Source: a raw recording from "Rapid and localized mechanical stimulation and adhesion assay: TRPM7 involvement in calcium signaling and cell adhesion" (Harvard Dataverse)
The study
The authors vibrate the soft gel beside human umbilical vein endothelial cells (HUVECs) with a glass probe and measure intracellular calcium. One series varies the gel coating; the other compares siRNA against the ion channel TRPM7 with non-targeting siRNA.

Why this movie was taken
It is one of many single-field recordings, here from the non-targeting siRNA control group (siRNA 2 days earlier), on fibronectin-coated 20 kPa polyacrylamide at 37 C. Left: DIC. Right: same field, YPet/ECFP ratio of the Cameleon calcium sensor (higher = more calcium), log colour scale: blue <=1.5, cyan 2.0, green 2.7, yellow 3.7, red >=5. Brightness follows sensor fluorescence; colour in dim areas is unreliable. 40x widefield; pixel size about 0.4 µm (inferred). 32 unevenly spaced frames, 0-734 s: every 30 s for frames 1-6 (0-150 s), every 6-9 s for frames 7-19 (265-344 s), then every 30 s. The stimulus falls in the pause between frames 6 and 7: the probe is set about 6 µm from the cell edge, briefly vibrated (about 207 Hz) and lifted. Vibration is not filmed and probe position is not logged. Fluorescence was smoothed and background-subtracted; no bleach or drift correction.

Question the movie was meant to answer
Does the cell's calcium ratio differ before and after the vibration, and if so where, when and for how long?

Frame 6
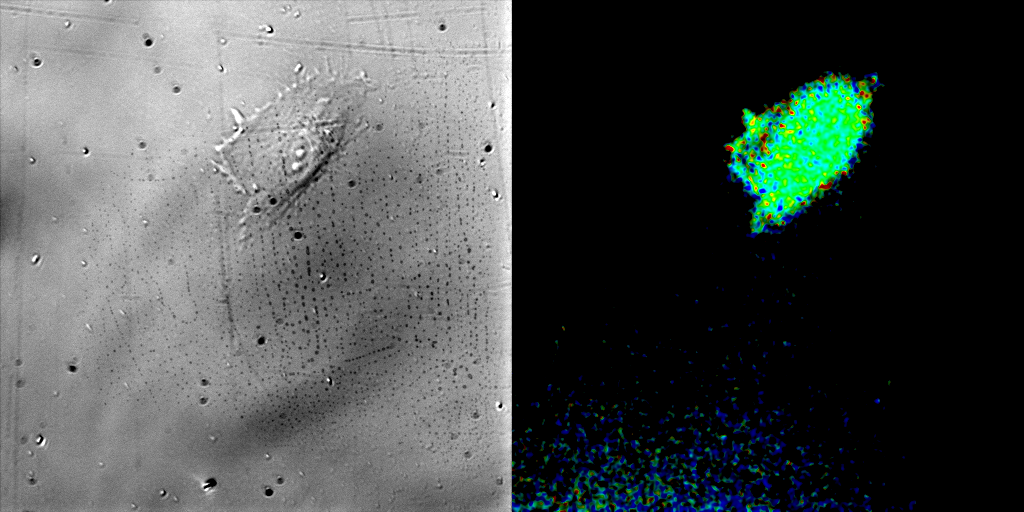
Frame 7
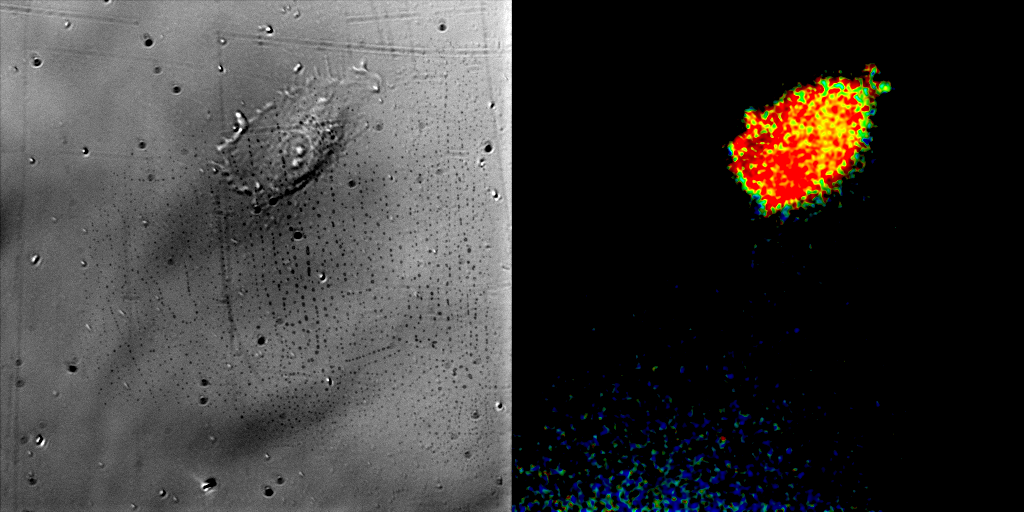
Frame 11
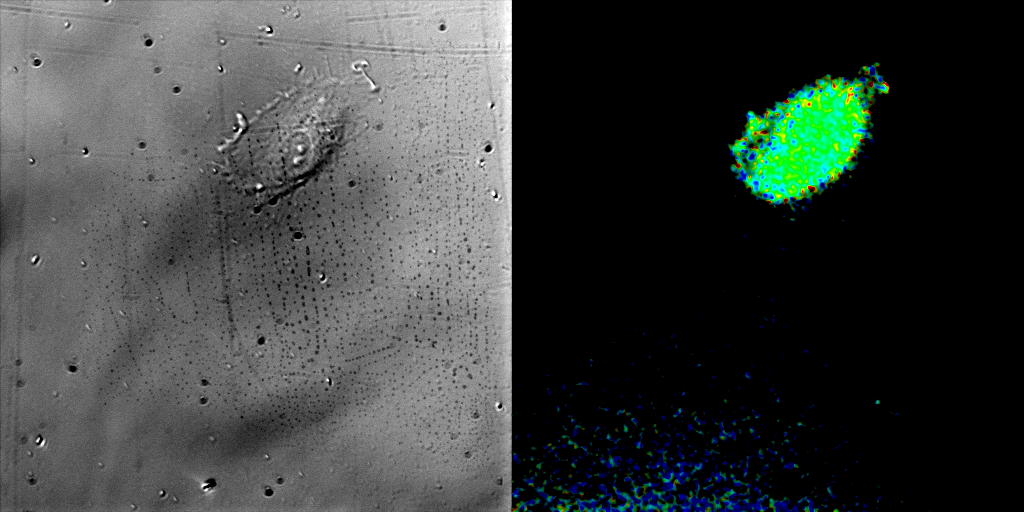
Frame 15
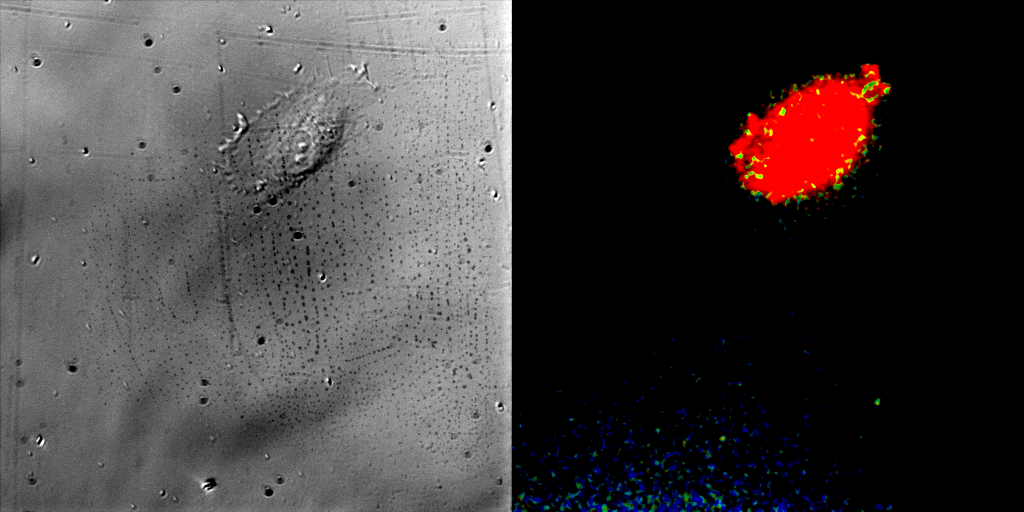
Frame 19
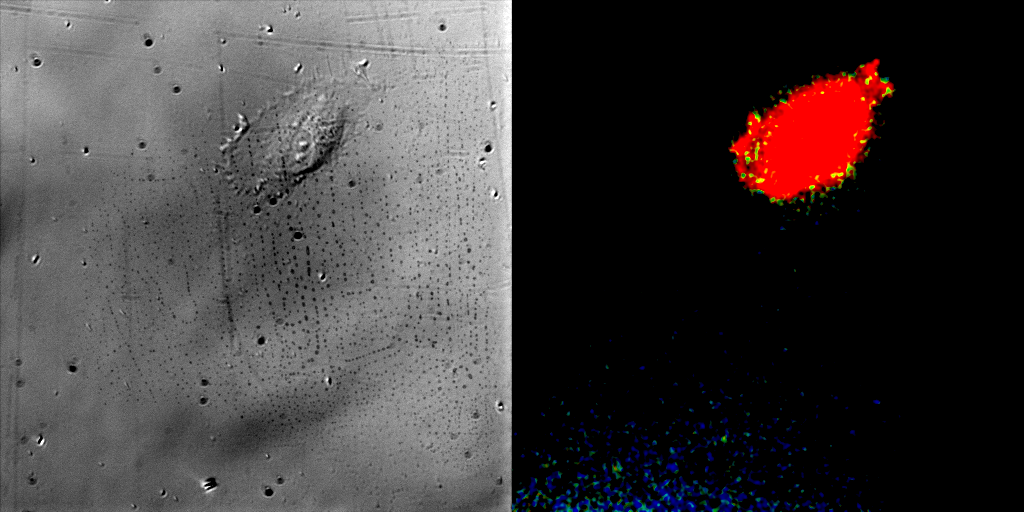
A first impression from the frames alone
A second, larger calcium rise starts after near-complete recovery and crosses the cell as a wave. Seen: the body is back to about 2.5 in frame 11. In frame 12 the tail and lamella side is at the scale limit while the nuclear and opposite end is only slightly raised, and by frame 14 the whole body is capped. By the recording schedule this starts more than 20 s after imaging resumes, with the probe already lifted. A simple stretch-opened influx would be expected to peak with the stimulus and decay. Inference: a delayed step may have brought one side of the cell to threshold, such as IP3 build-up, store refilling, a slow membrane leak or released ATP. The wave starts on the side that was highest in frame 7, which suggests that a local site stayed sensitised although its calcium had returned almost to rest.

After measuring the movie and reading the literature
Delayed second calcium wave in one vibrated cell
In 1 of 6 vibrated blood-vessel cells examined, calcium almost returned to rest after the first response and then rose again about half a minute into filming, starting at the end where the tail had just pulled in and staying high for about 100 seconds.

What cannot be tested comes first: no raw channels, probe position, drug, dye or unstimulated control was available, so the cause of this event is unknown. What follows concerns one cell, seen in 1 of 6 movies.

When filming resumed after the vibration, calcium was high, highest at the lower-left, and falling fast: the median ratio went from 4.44 to 2.52 in 24 s, against about 2.44 at rest. At 289 s (frame 11) the cell was nearly even, with no raised lower-left side. At 298 s the lower-left end was at the scale limit and the far end near 3.0. The slope was 0.448 log units per 100 px; no other frame exceeds 0.162. Six seconds later every part was above 4.4. The ratio stayed at or near the cap until about 404 s, then recovered to 2.57. The first reader's observation is therefore right, but 'larger' is not shown: the scale caps at 5 and the first peak was not filmed.

Smoothing, display scaling or frame excerpting would not create a one-sided rise in a fixed mask. The gel, focus and shading were steady from frame 11 to 12. Capping does hide the peak, and the channel check is weak: inferred ECFP falls with the rise, but it also drifted by as much beforehand.

The lower-left tail was still emptying at frames 7-9 and was gone about 20 s before the wave. A bright DIC spot at its base changed abruptly between frames 11 and 12, unlike 7 other edge spots and 76 spot-intervals elsewhere. It was chosen after the fact and could be a result of the calcium rise. The second wave's pattern matches that of frame 7 (rho 0.79), so the same side probably led twice.

My best explanation, about even odds, is a second regenerative store release from the disturbed edge. Renewed influx or injury there is a close rival at about 35%. The reader's sensitised site gains no support from frame 11.

None of five other cells shows a comparable event. Only two of them responded strongly, and one of those has a small, slow late rise. A 10% tile threshold flags those two cells as well (20 of 23 and 6 of 20 tiles), so only the size and abruptness set this cell apart.

The paper keeps one maximum per cell and mentions no second rise. The nearest work, from the same group, describes a single whole-cell response needing entry, PLC and ER stores. Oscillations after wounding are known in corneal endothelium; sustained pulling gave none in aortic endothelial cells. This is a new case of a known kind.

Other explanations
1. Renewed influx or reopened membrane injury at the retracted edge: about 35%. For: tail retraction just before, onset there, long plateau. Against: calcium had fallen evenly to 2.52 with no raised side at f11 (rho -0.21), and it recovers. No dye.
2. Unlogged second touch: about 7%. For: f11-f12 is 9 s, not 6-7 s. Against: no gel, focus or shading change; another 9 s gap (335-344 s) has no visible new event, though the cell was capped then.
3. Spontaneous transient: about 6%. For: seen once. Against: no comparable rise in six pre-stimulus baselines of 120-180 s, though these are short, and same starting side as f7.
4. Imaging artefact: about 2%.
ATP as a trigger is untested. 'A site stayed sensitised' is not supported by any residual signal at f11 and cannot be separated from that edge simply being the most disturbed.

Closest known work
Nearest: PMC3203865 (opened, Results and much of Discussion). Same group, HUVECs on gel, similar vibration and sensor; 80% whole-cell responses needing influx, PLC and ER stores. Same: system, and stronger response near the probe. Different: one response described; left as new is a second, delayed rise after near-recovery, in one cell.
PMC6409003 (opened): wounded bovine corneal endothelial monolayers; of the 94% of cells that responded, 64% oscillated, with IP3 and external ATP implicated. Same: repeated rises after mechanical insult. Different: cell, monolayer, wounding.
PMC4337650 (opened, passages): laser-tweezer force gives delayed ER release and oscillations in human mesenchymal stem cells, but not in bovine aortic endothelial cells. The latter counts against a general endothelial rule.
PMC8058710 (opened, passages): HEK cells near a cavitation bubble; fast large responses with membrane poration, slower ones without. Bears on rival 1.
PMC4203723 (not opened; abstract opening only): prolonged stretch starts oscillations in stem cells.

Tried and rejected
Second probe contact at f11-f12: no DIC sign. A shading change at f13-f14 (17.0) follows the wave, and one as large at f5-f6 (16.9) has no calcium rise. Movement as source of the f12 slope: fixed mask, centroid shift <1 px; slope 0.448 against at most 0.162 in all other frames. Residual hot spot at f11: not found. First channel test used pixels chosen from f6-f20; repeated with f11-chosen pixels, and still limited by drift. Comparing the two peaks: not possible. Literature: 10 searches found no HUVEC second rise after local vibration; they cover only openly licensed titles and abstracts.

